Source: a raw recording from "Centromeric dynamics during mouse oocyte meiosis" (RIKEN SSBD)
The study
The collection holds confocal time-lapses of mouse oocytes on SUMO, PIAS ligases, Sgo2 and PP2A at centromeres, and on centromeric cohesion. Related movies show oocytes expressing CENP-C alone, or CENP-C fused to the SUMO ligase PIAS1 or to its dominant-negative C350S form.

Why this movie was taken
It is one recording of many, of an oocyte expressing mNeonGreen-CENP-C without PIAS1. It is probably a comparison for the PIAS1 fusions, but the record does not say so. Left panel: fluorescence, a maximum projection of 10 planes 2.7 µm apart, so depth is lost; green is mNeonGreen-CENP-C (a centromere protein), magenta is H2B-mCherry (chromosomes). Right panel: transmitted light, middle plane only. The field is 30 µm wide, 0.068 µm per pixel. There are 59 frames about 15 min apart, from 0 to 872.7 min; 6 are missing and black. The stage at the first frame is not recorded, and no treatment is stated. Whole-field jumps are probably the microscope re-centring. Images are smoothed, gamma 0.8, with fixed contrast per channel; bleaching is uncorrected.

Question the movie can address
How do the arrangement of the chromosomes and the position and brightness of the CENP-C signal change, if at all, during the recording?

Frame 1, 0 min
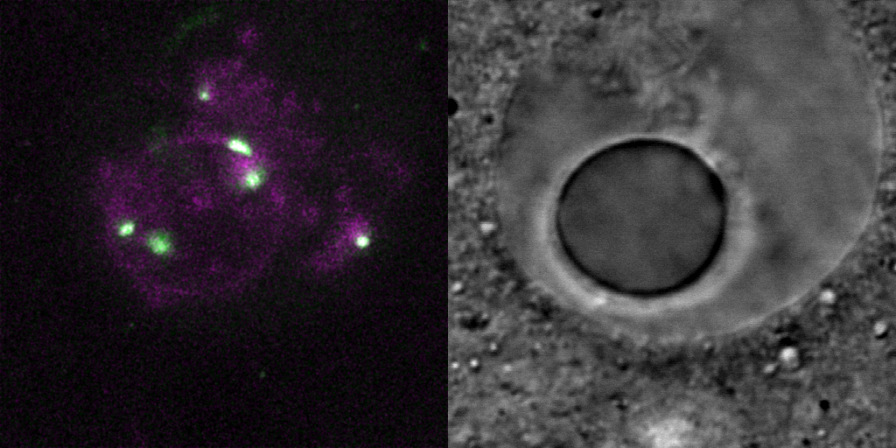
The mouse oocyte is still in prophase I arrest: its large nucleus, the germinal vesicle, is intact, with a sharp boundary against the granular cytoplasm and one prominent nucleolus about 11 µm across. Inside are 20 bivalents, pairs of homologues joined by crossovers and held by cohesin. In fully grown oocytes generally, high cAMP keeps CDK1 inactive; when that brake is released the envelope breaks down, chromosomes condense, a spindle assembles without centrosomes, and homologues separate at anaphase I while sister centromeres stay together.

H2B-mCherry shows decondensed chromatin, partly wrapped around the nucleolus as a thin rim and partly in loose patches away from it. This suggests at least a partly surrounded-nucleolus configuration, which elsewhere goes with readiness to mature.

CENP-C, the inner-kinetochore protein that links centromeric chromatin to the outer kinetochore, is concentrated in about six bright foci, most of them near the nucleolus. With 40 homologue centromeres expected, each focus probably contains several, clustered in shared heterochromatin, though projection could also superimpose some.

The recording can show whether these clusters disperse and how CENP-C behaves if meiosis resumes, probably as a baseline for oocytes in which PIAS1 is tethered to centromeres.

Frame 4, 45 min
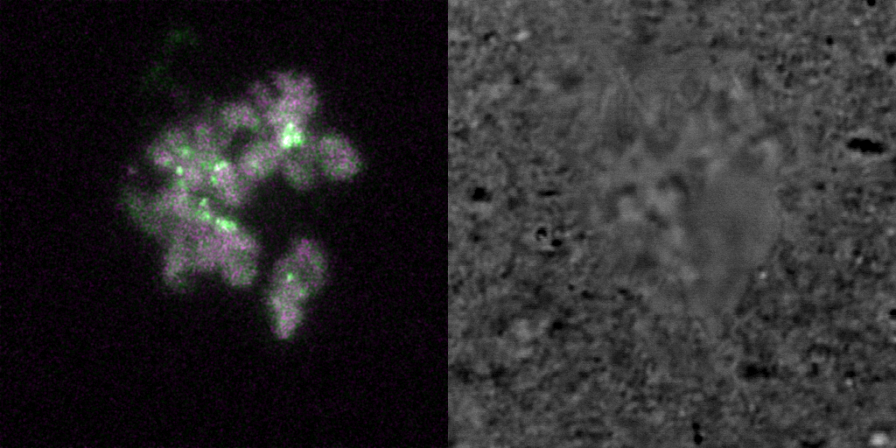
The oocyte has resumed meiosis: between 15 and 45 min the germinal vesicle broke down. At 0 and 15 min the intact nucleus still held a diffuse CENP-C pool about three times brighter than the cytoplasm, although by 15 min the nucleolus already had a rougher, notched edge, perhaps the start of its disassembly. By 45 min that pool no longer fills the space around the chromosomes, and no nucleolus is visible. The envelope is not resolved in the imaged plane, so remnants may persist; a small granule-poor patch is probably part of the former nucleoplasm. CDK1 activation is the likely driver, through phosphorylation of lamins, nuclear pores and nucleolar proteins, with condensin compacting the chromatin.

H2B-mCherry has gathered from faint patches into thick, bright bodies, mostly in one irregular mass with one group apart, so the bivalents are condensing but show no spindle alignment.

The large CENP-C clusters have largely given way to smaller foci, some still grouped, as expected if condensation pulls shared heterochromatin apart. A weaker CENP-C signal now covers the chromosome bodies, and relative to H2B it is about 2.5 times stronger than at 15 min, which simple mCherry bleed-through would not produce. The former nuclear pool, or cytoplasmic CENP-C admitted by breakdown, may have bound nucleosomes outside centromeres, helped by overexpression.

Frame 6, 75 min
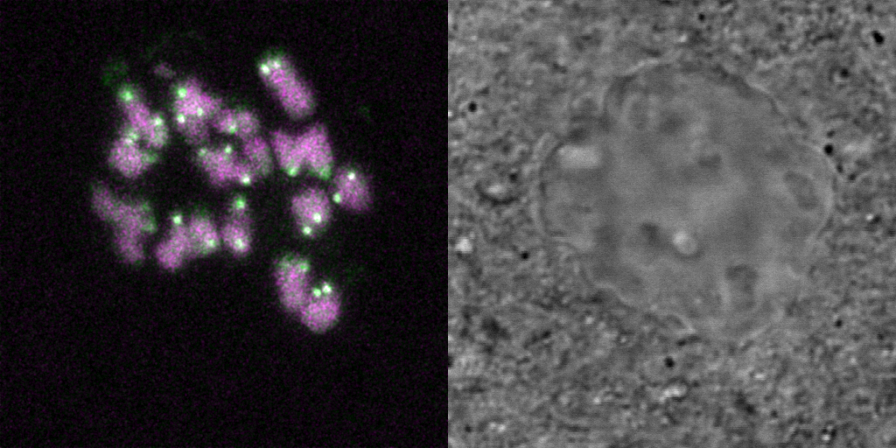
The oocyte has resolved its condensed chromatin into separate bivalents. H2B-mCherry now marks compact, sharp-edged bodies spread through the former nuclear volume, and condensin probably drives this individualisation. They show no common axis or plate, so there is no sign of spindle alignment yet.

CENP-C now sits in roughly 25 to 30 discrete foci, often two per body and near chromosome ends, as expected for mouse telocentric chromosomes. Each focus is probably one homologue's paired sister centromeres, with some hidden by projection. Several pairs lie close together, as on a bivalent not yet stretched by microtubules. The arms carry about a third less CENP-C relative to H2B than at 45 min, so loosely bound CENP-C may be leaving.

The bivalents occupy a clear zone about 19 µm wide with a lobed border. Envelope remnants probably still mark this border and help to keep organelles out, even though the nucleus has already lost its diffuse CENP-C pool. The nucleolus remains absent.

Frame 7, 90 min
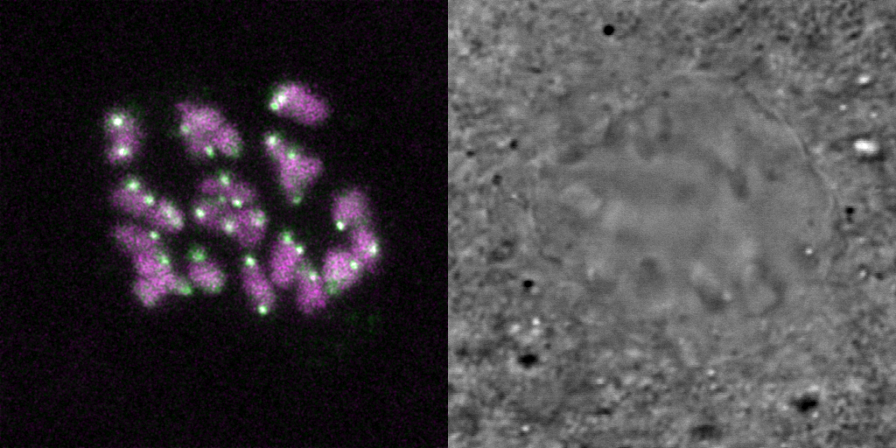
The oocyte is probably in early prometaphase I: its bivalents have moved and turned relative to one another but have formed neither a plate nor a common axis. The set as a whole has not gathered, since it still measures about 21 by 18 µm, so any forces from early microtubules or actin are rearranging bivalents locally rather than drawing them together.

The border of the clear zone has faded and is partly lost on its lower side, as expected if envelope remnants are dispersing, although a focal shift could contribute. Granules still stay mostly outside, so the former nucleoplasm is mixing slowly with the cytoplasm.

CENP-C remains in roughly 25 to 30 bright foci. Some elongated bodies carry foci near opposite ends, 2 to 3 µm apart, while others keep a pair less than 1 µm apart. Microtubule pulling on homologous kinetochores may be starting, but one body had similarly separated foci at 75 min, so orientation and projection could explain the difference.

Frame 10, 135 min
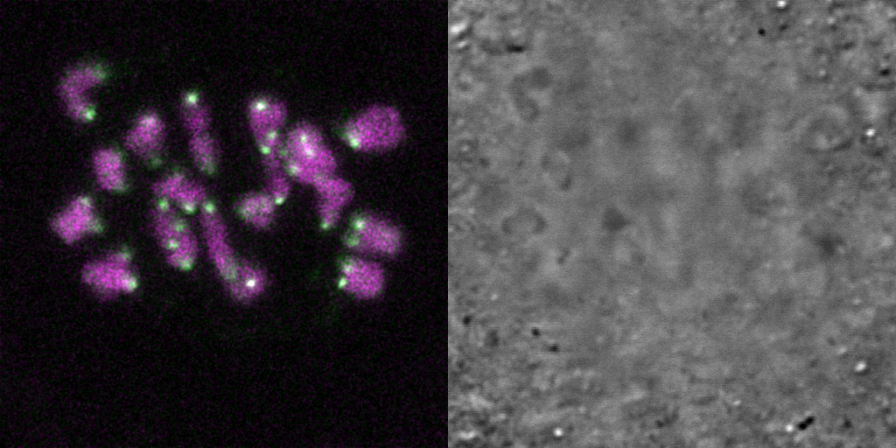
The oocyte has pushed its bivalents outward and turned many of them, as expected when a young microtubule mass grows among them in prometaphase I. The chromosome set lengthened from about 21 µm at 90 min to about 26 µm at 105 min and remains about 24 µm long, while the area it spans grew by more than a third.

At 135 min, outer bivalents on both flanks carry CENP-C foci on their inner side, with arms outward; several did so at 105 min. In other mouse oocyte studies, kinetochores face a central microtubule ball while chromokinesins push the arms outward. That probably applies here, but tubulin is unlabelled, and no plate or bipolar axis is evident.

Some central bivalents are slender, with foci about 5 µm apart, suggesting early stretching of homologues, though overlap in projection could mimic it. CENP-C stays focal, and its haze on the arms keeps fading relative to H2B.

The envelope-like border, still partly visible at 105 min, is gone by 135 min. The broad granule-poor centre persists, perhaps because microtubules exclude organelles.

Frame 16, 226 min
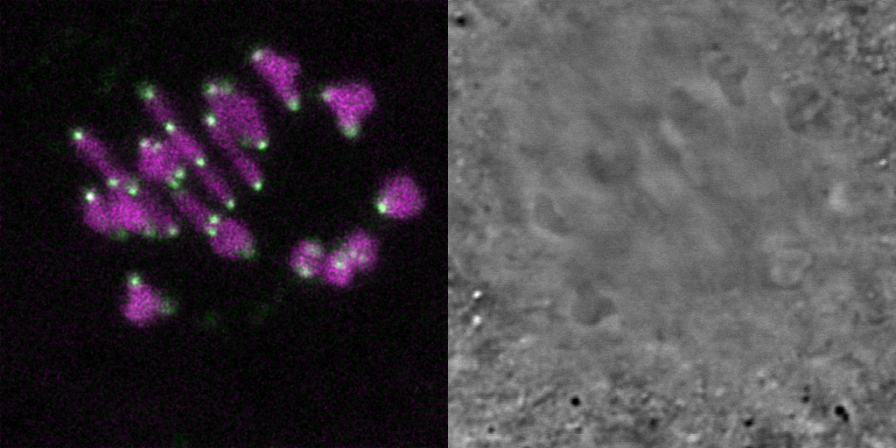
The oocyte has built a probable bipolar axis by mid-prometaphase I, and many of its bivalents now align along it. The common slant appears in several bivalents by about 166 min and is clear by 196 to 211 min. Slender bivalents lie side by side with CENP-C foci at both ends, roughly 5 to 7 µm apart, as expected if homologous kinetochores are pulled toward opposite poles while crossovers and arm cohesion hold. The longest separation barely exceeds that at 135 min, so the main change is shared orientation. Transmitted light shows faint streaks along the same axis, probably spindle fibres.

Some outer bivalents keep their arms outward, but their foci have separated 3 to 4 µm along this axis. The set still spans about 23 µm, with a chromosome-free gap inside an arc. This may be the prometaphase belt known from other mouse oocytes, seen obliquely. Several rounded bivalents have no readable orientation, and no compact plate has formed.

CENP-C foci keep about the same brightness, but the haze on the arms has continued to fade, to roughly 60% of its 135 min level relative to H2B. Loosely bound CENP-C is probably leaving the arms while centromeres retain theirs.

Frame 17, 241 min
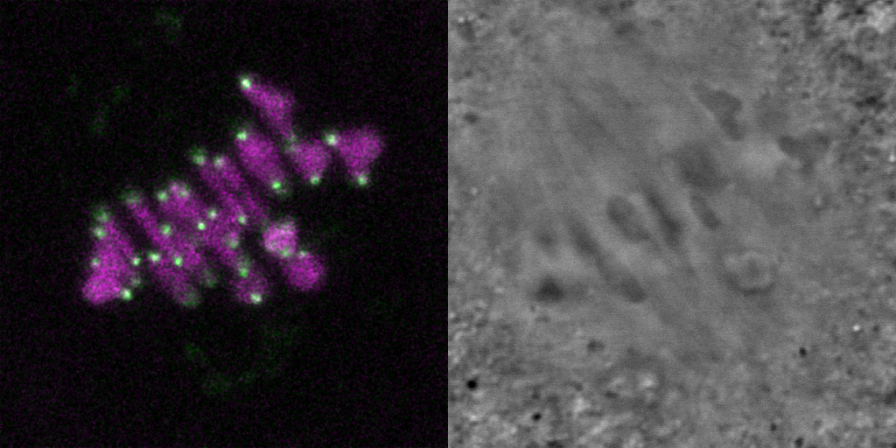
The oocyte now holds its bivalents in a band across the probable spindle axis, consistent with a prometaphase belt seen nearly edge-on. Along that axis, the chromosome set has narrowed from roughly 18 to 13 µm in 15 min. It still spans about 22 µm across the axis, and most of the chromosome-free gap has closed. Congression, with kinetochore pulling and chromokinesins moving bivalents toward the spindle middle, could cause this. A tilt of the whole spindle would also turn an oblique ring into a band, and both may contribute, because depth is lost and bivalents cannot be traced individually through the jump.

Many bivalents lie parallel, with CENP-C foci facing both sides of the band; clear pairs are about 4 to 5 µm apart, so homologues remain linked under probable tension. The foci do not form two even rows, and two rounded bivalents sit off the band's flank, so this is not yet a tight metaphase plate. In transmitted light, fibre-like streaks now run past the aligned bivalents on both sides, strengthening the case for a bipolar spindle.

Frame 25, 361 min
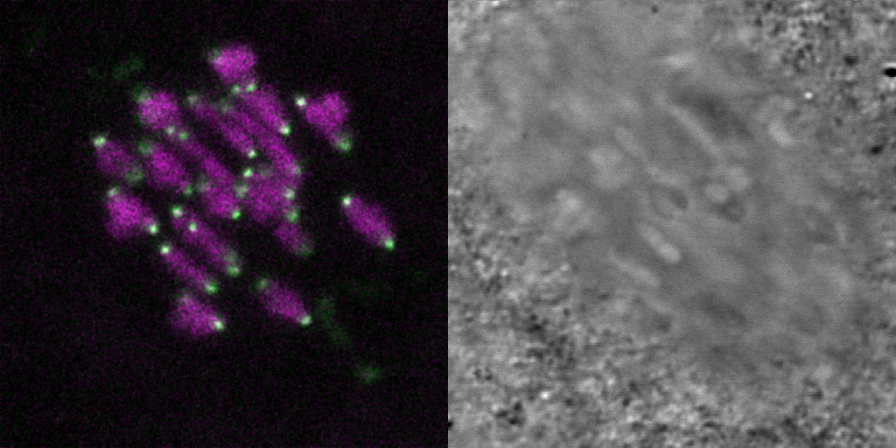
The oocyte keeps most bivalents stretched along the spindle axis, but has not settled into a stable metaphase plate. By 256 min the belt had tightened to a compact band, with one rounded bivalent far toward a pole and both its CENP-C foci on the poleward side, as if its homologues were attached to one pole. At 286 min a curved bivalent near that pole had foci at both ends, and by 316 min no bivalent remained isolated there. Error correction followed by congression is likely, although the two cannot be securely matched across the gap.

The set then broadened to roughly 19 µm along the axis and 18 µm across. The spindle probably tilted, since many bivalents pair a sharp focus with a hazy one, as if at different depths. Clear foci pairs remain about 4 µm apart, so strong foreshortening is doubtful and bivalents may also be scattered along the axis. Homologues remain joined, with no sign of anaphase, and CENP-C stays focal.

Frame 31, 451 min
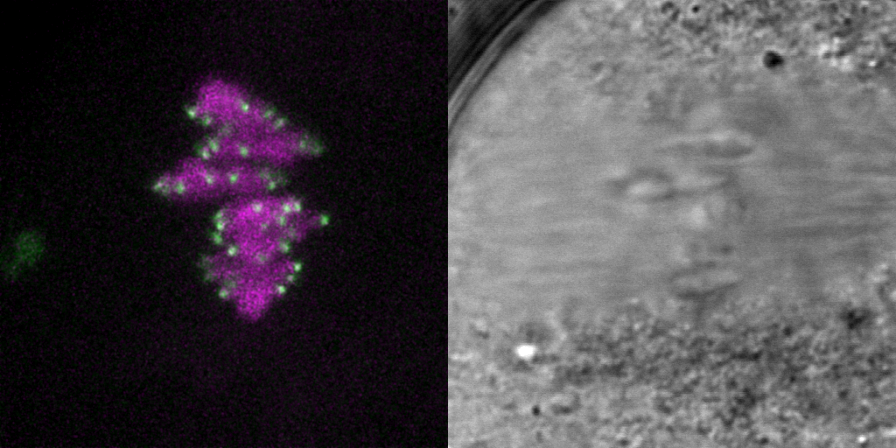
The oocyte has turned its spindle and gathered the bivalents into a tighter, still stepped band, approaching metaphase I. Their axis swung from about 45° to nearly level, mostly after 406 min, and fibre-like streaks in transmitted light now run the same way. Hazy patches beyond both sides of the chromosomes rotated with it, so they probably mark the pole regions. Similar ribbons lay at the edge of the germinal vesicle at 0 to 15 min, and in other mouse oocytes MTOCs stretch along the envelope and later merge into two poles (PMC4501430). Yet the patches appear in the H2B channel too, weakly but with the same shape, so they may be autofluorescent material near the poles rather than CENP-C. Until 436 min their projected separation grew from roughly 24 to 30 µm, which suggests that a tilted spindle levelled, lengthened, or both. This makes moderate foreshortening at 361 min more plausible than I allowed.

The set narrowed from about 19 to 12 µm along the axis. Levelling explains part of this, and congression of the outlying bivalents probably adds to it. Many CENP-C foci face opposite sides, about 5 µm apart in places, without anaphase separation.

The cell edge entered view from 421 min. If the field follows the chromosomes, the spindle has probably neared the cortex, as actin-driven migration does in other mouse oocytes.

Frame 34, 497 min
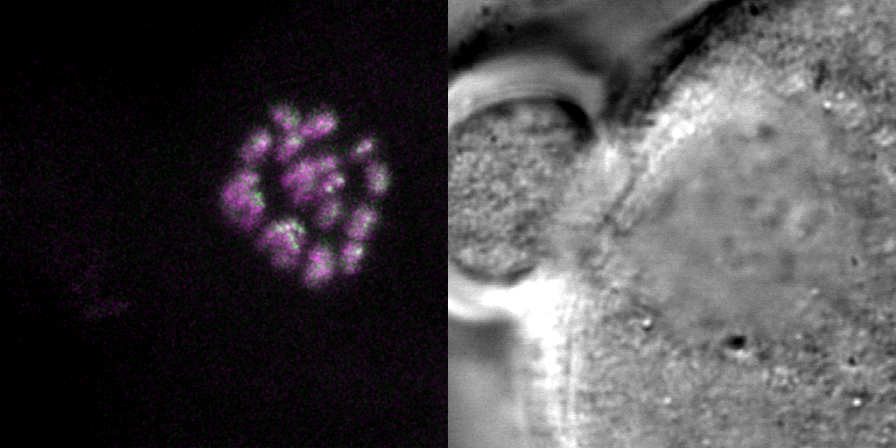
The oocyte has probably separated its homologues and is extruding, or has just extruded, its first polar body. At 466 min homologues were still joined, with CENP-C foci at opposite ends of slanted bivalents and one hazy pole patch within about 5 µm of the cell edge, which supports a cortical spindle. By 497 min a rounded, granular body about 13 µm across sits against the oocyte, so anaphase onset and protrusion both fell in the unseen 31 minutes. APC/C activation probably released separase to cleave arm cohesin, while Sgo2-PP2A protected the cohesin at centromeres. In other mouse oocytes the loss of CDK1 activity also drives the spindle into the cortex, which protrudes while anaphase progresses (PMC6168559).

The retained chromosomes form a rough ring about 12 µm wide with several inside it, lying in the oocyte's granule-poor zone. About 14 bodies are resolved, compatible with 20 dyads partly overlapping in an end-on view. One has two CENP-C foci less than 1 µm apart, perhaps paired sister centromeres. A faint H2B patch near the polar body may be its chromosomes.

CENP-C has spread back over the chromosome arms: relative to H2B, the arm signal rose about 2.6-fold since 466 min. The brightest foci dimmed by less than 10%, so they mainly stand out less. Because arm CENP-C rose while H2B dimmed slightly, depth cannot explain this; renewed binding outside centromeres as CDK1 activity falls is one guess.

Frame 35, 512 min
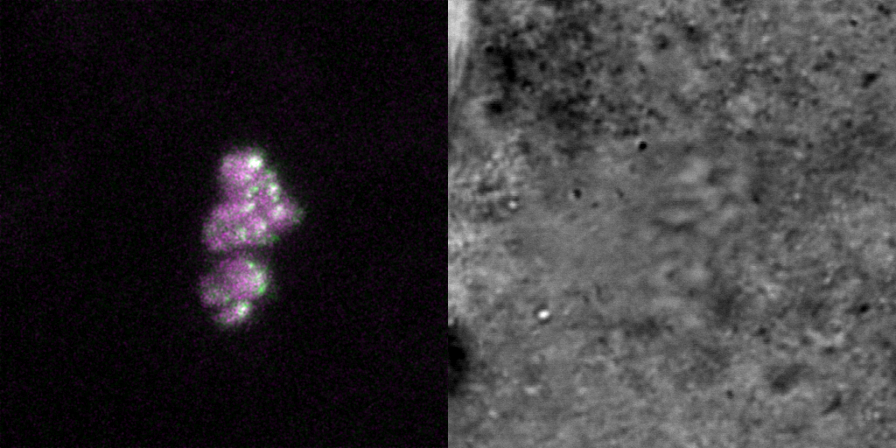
The oocyte's retained chromosomes now lie as a one-sided plate, probably late anaphase or telophase I. The loose ring at 497 min has become a band about 12 µm long and mostly 4 to 5 µm thick, with one cluster slightly apart. Because its length matches the former ring's width, the set has probably turned from end-on to edge-on; chromosomes may also have packed closer, but projection alone could close many gaps.

Many CENP-C foci lie on the band's inner side, away from the cell edge, with H2B-rich arms toward it. This fits co-oriented sister kinetochores pulled toward the inner pole with arms trailing, and argues against a metaphase II plate. The granule-poor zone between the chromosomes and that edge is probably the spindle midzone.

The polar body and its faint H2B patch are not visible, so their fate is unknown. CENP-C foci are bright and sharp, so centromeres have kept their CENP-C, while the arm signal remains high, slightly above its 497 min level relative to H2B. Its persistence in a second frame and a different view makes a focal artefact unlikely.

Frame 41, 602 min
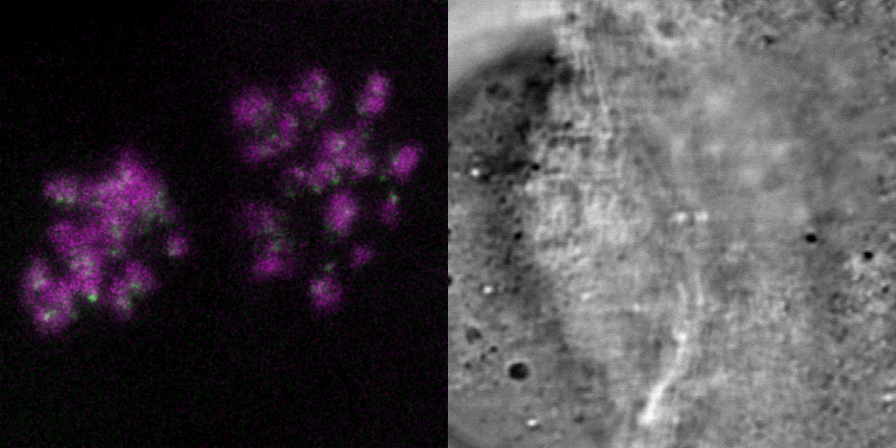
The oocyte has completed meiosis I and is probably entering prometaphase II. From 527 to 557 min its retained chromosomes packed into a cup, with CENP-C foci along the convex inner margin, as expected in telophase when kinetochores lead toward the inner pole. A thinner band at 572 min loosened into separate bodies by 587 min, spreading over about 13 by 16 µm at 602 min. No nucleus is evident, and the chromosomes stay condensed; oocytes generally pass between the divisions without S phase, probably helped here by CDK1 reactivation and a reassembling spindle.

A second chromosome set now lies beyond a membrane boundary, in the rounded polar body. Its chromosomes are also condensed and partly scattered, confirming extrusion and homologue separation.

The CENP-C haze on the arms stayed high until 557 min, then fell by more than half relative to H2B by 572 min. The fall is too abrupt for bleaching, and comes just before the chromosomes loosen, so weaker off-centromere binding as CDK1 rises is a reasonable guess. By 602 min the brightest foci are only about half to two-thirds as bright relative to H2B as at 466 min. Sister centromeres resolving into separate foci, depth and some CENP-C loss could each contribute.

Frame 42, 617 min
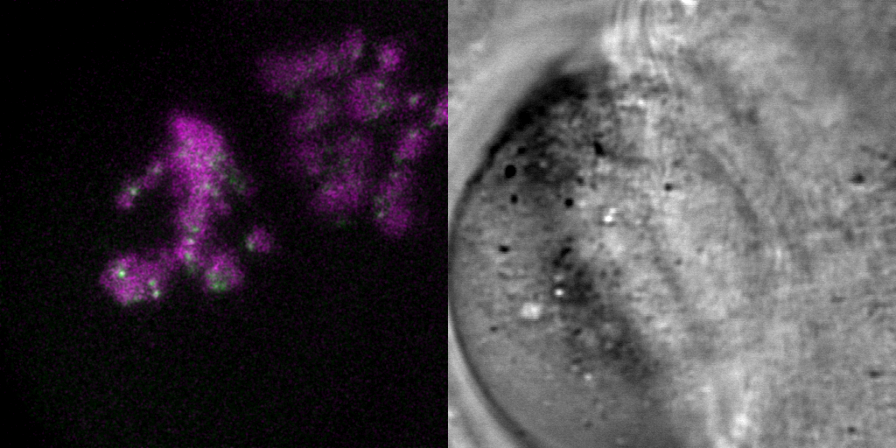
The polar body's chromosomes are clumping into a disordered mass, while the oocyte's retained chromosomes stay condensed and scattered without a plate. In the polar body, the dispersed group at 602 min now appears as a thick, continuous H2B-bright column joined to rounder clumps, with a few chromosomes outside it. Chromosome stickiness or a failing spindle could cause this, but rotation could superimpose chromosomes in the projection; one frame cannot separate these.

Sharp CENP-C foci persist there, including a pair about 0.8 µm apart, possibly sister centromeres still held together, so the polar body has not lost its centromeric CENP-C.

The retained set remains several separate groups with gaps, consistent with continuing prometaphase II, though the field edge cuts it. Its dimness may reflect depth.

The polar body's curved outline now suggests a cell at least 20 µm across, wider than the 13 µm body that was protruding at 497 min.

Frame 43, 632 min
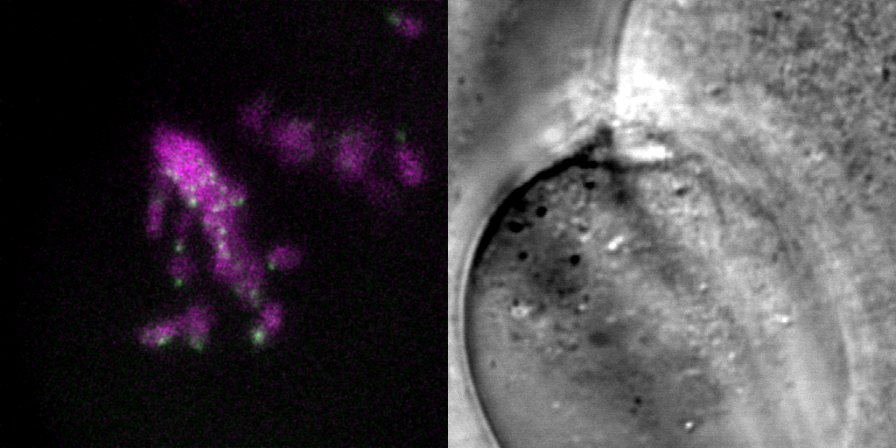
The polar body's chromosomes remain clumped, and the mass is changing shape inside it. Measured against nearby granules and droplets, its bright end has moved about 3 µm toward the point where polar body and oocyte meet. The column has also tilted and lengthened from roughly 10 to 13 µm, with several condensed chromosomes still outside it. Chance superposition is now less likely, but sticking chromosomes and a poorly organised plate on a residual spindle both remain possible, since sharp CENP-C foci lie along much of its length.

One outlying H2B body has foci about 2.4 µm apart at opposite ends; it could be separated sisters or two overlapping chromosomes.

Only four or five faint bodies of the oocyte's set are visible, in a broken row, with another near the field edge. Most have probably left the imaged volume, so this is not evidence of a plate or chromosome loss.

The clearer membrane now puts the polar body at about 26 µm across.

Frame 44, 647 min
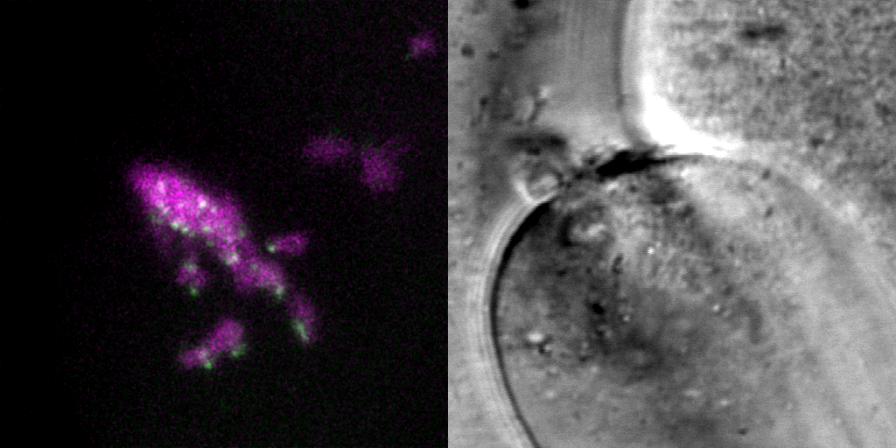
The polar body keeps its chromosomes in one elongated mass. The column has turned about 20° relative to its 632 min axis and remains about 13 µm long, so the earlier lengthening did not clearly continue. Its bright, thicker end still reaches the cell edge in projection, which fits attachment near the cortex or a chance position; no spindle can be seen.

CENP-C foci now line much of one flank of the thick part, while others lie within it. This is more order than a random clump would need, so a poorly organised plate gains slight support, although rotation could also expose a different side. The outlying body still carries two foci, now about 2 µm apart, without progressive separation. Other outliers persist, so gathering is incomplete.

Small rounded bodies now visible just outside the polar body may be fragments, but the imaged plane has shifted. The oocyte's remaining faint chromosomes are too few to stage.

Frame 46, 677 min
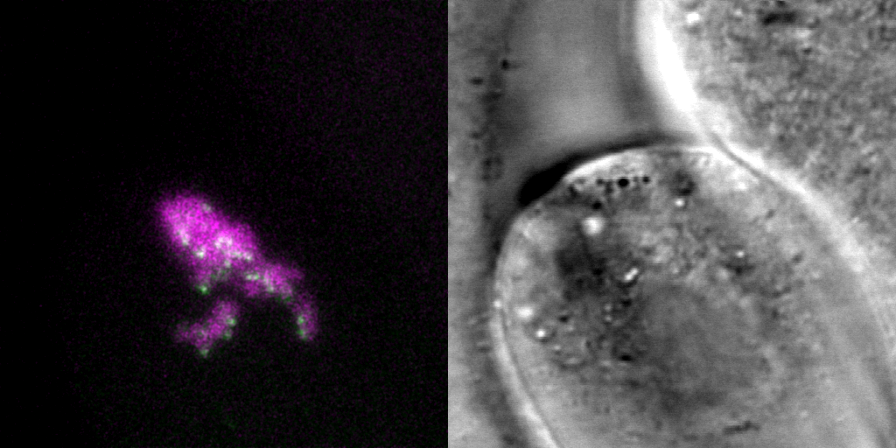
The polar body is still drawing its chromosomes together, and several outliers from 647 min have reached the main mass. One had merged by 662 min and a second by 677 min, while the tail chromosome now looks continuous with it. End to end, the set shortened from roughly 17 to 14 µm; the lower group remains separate. Real gathering, rotation or both could contribute.

Since 662 min a rounded, granule-poor zone about 10 µm wide is clear in the polar body, although a focal shift may have revealed it. The chromosomes partly surround it, and many CENP-C foci on the mass, tail and lower group face toward it. This resembles kinetochores facing a central microtubule mass with arms outward, so a residual, poorly bipolar spindle is plausible; tubulin is unlabelled, and this is not a normal plate.

The bright end now lies about 2 µm inside the cell edge, which weakens the suggested cortical attachment. The oocyte's chromosomes have left view, so its meiosis II stage cannot be judged.

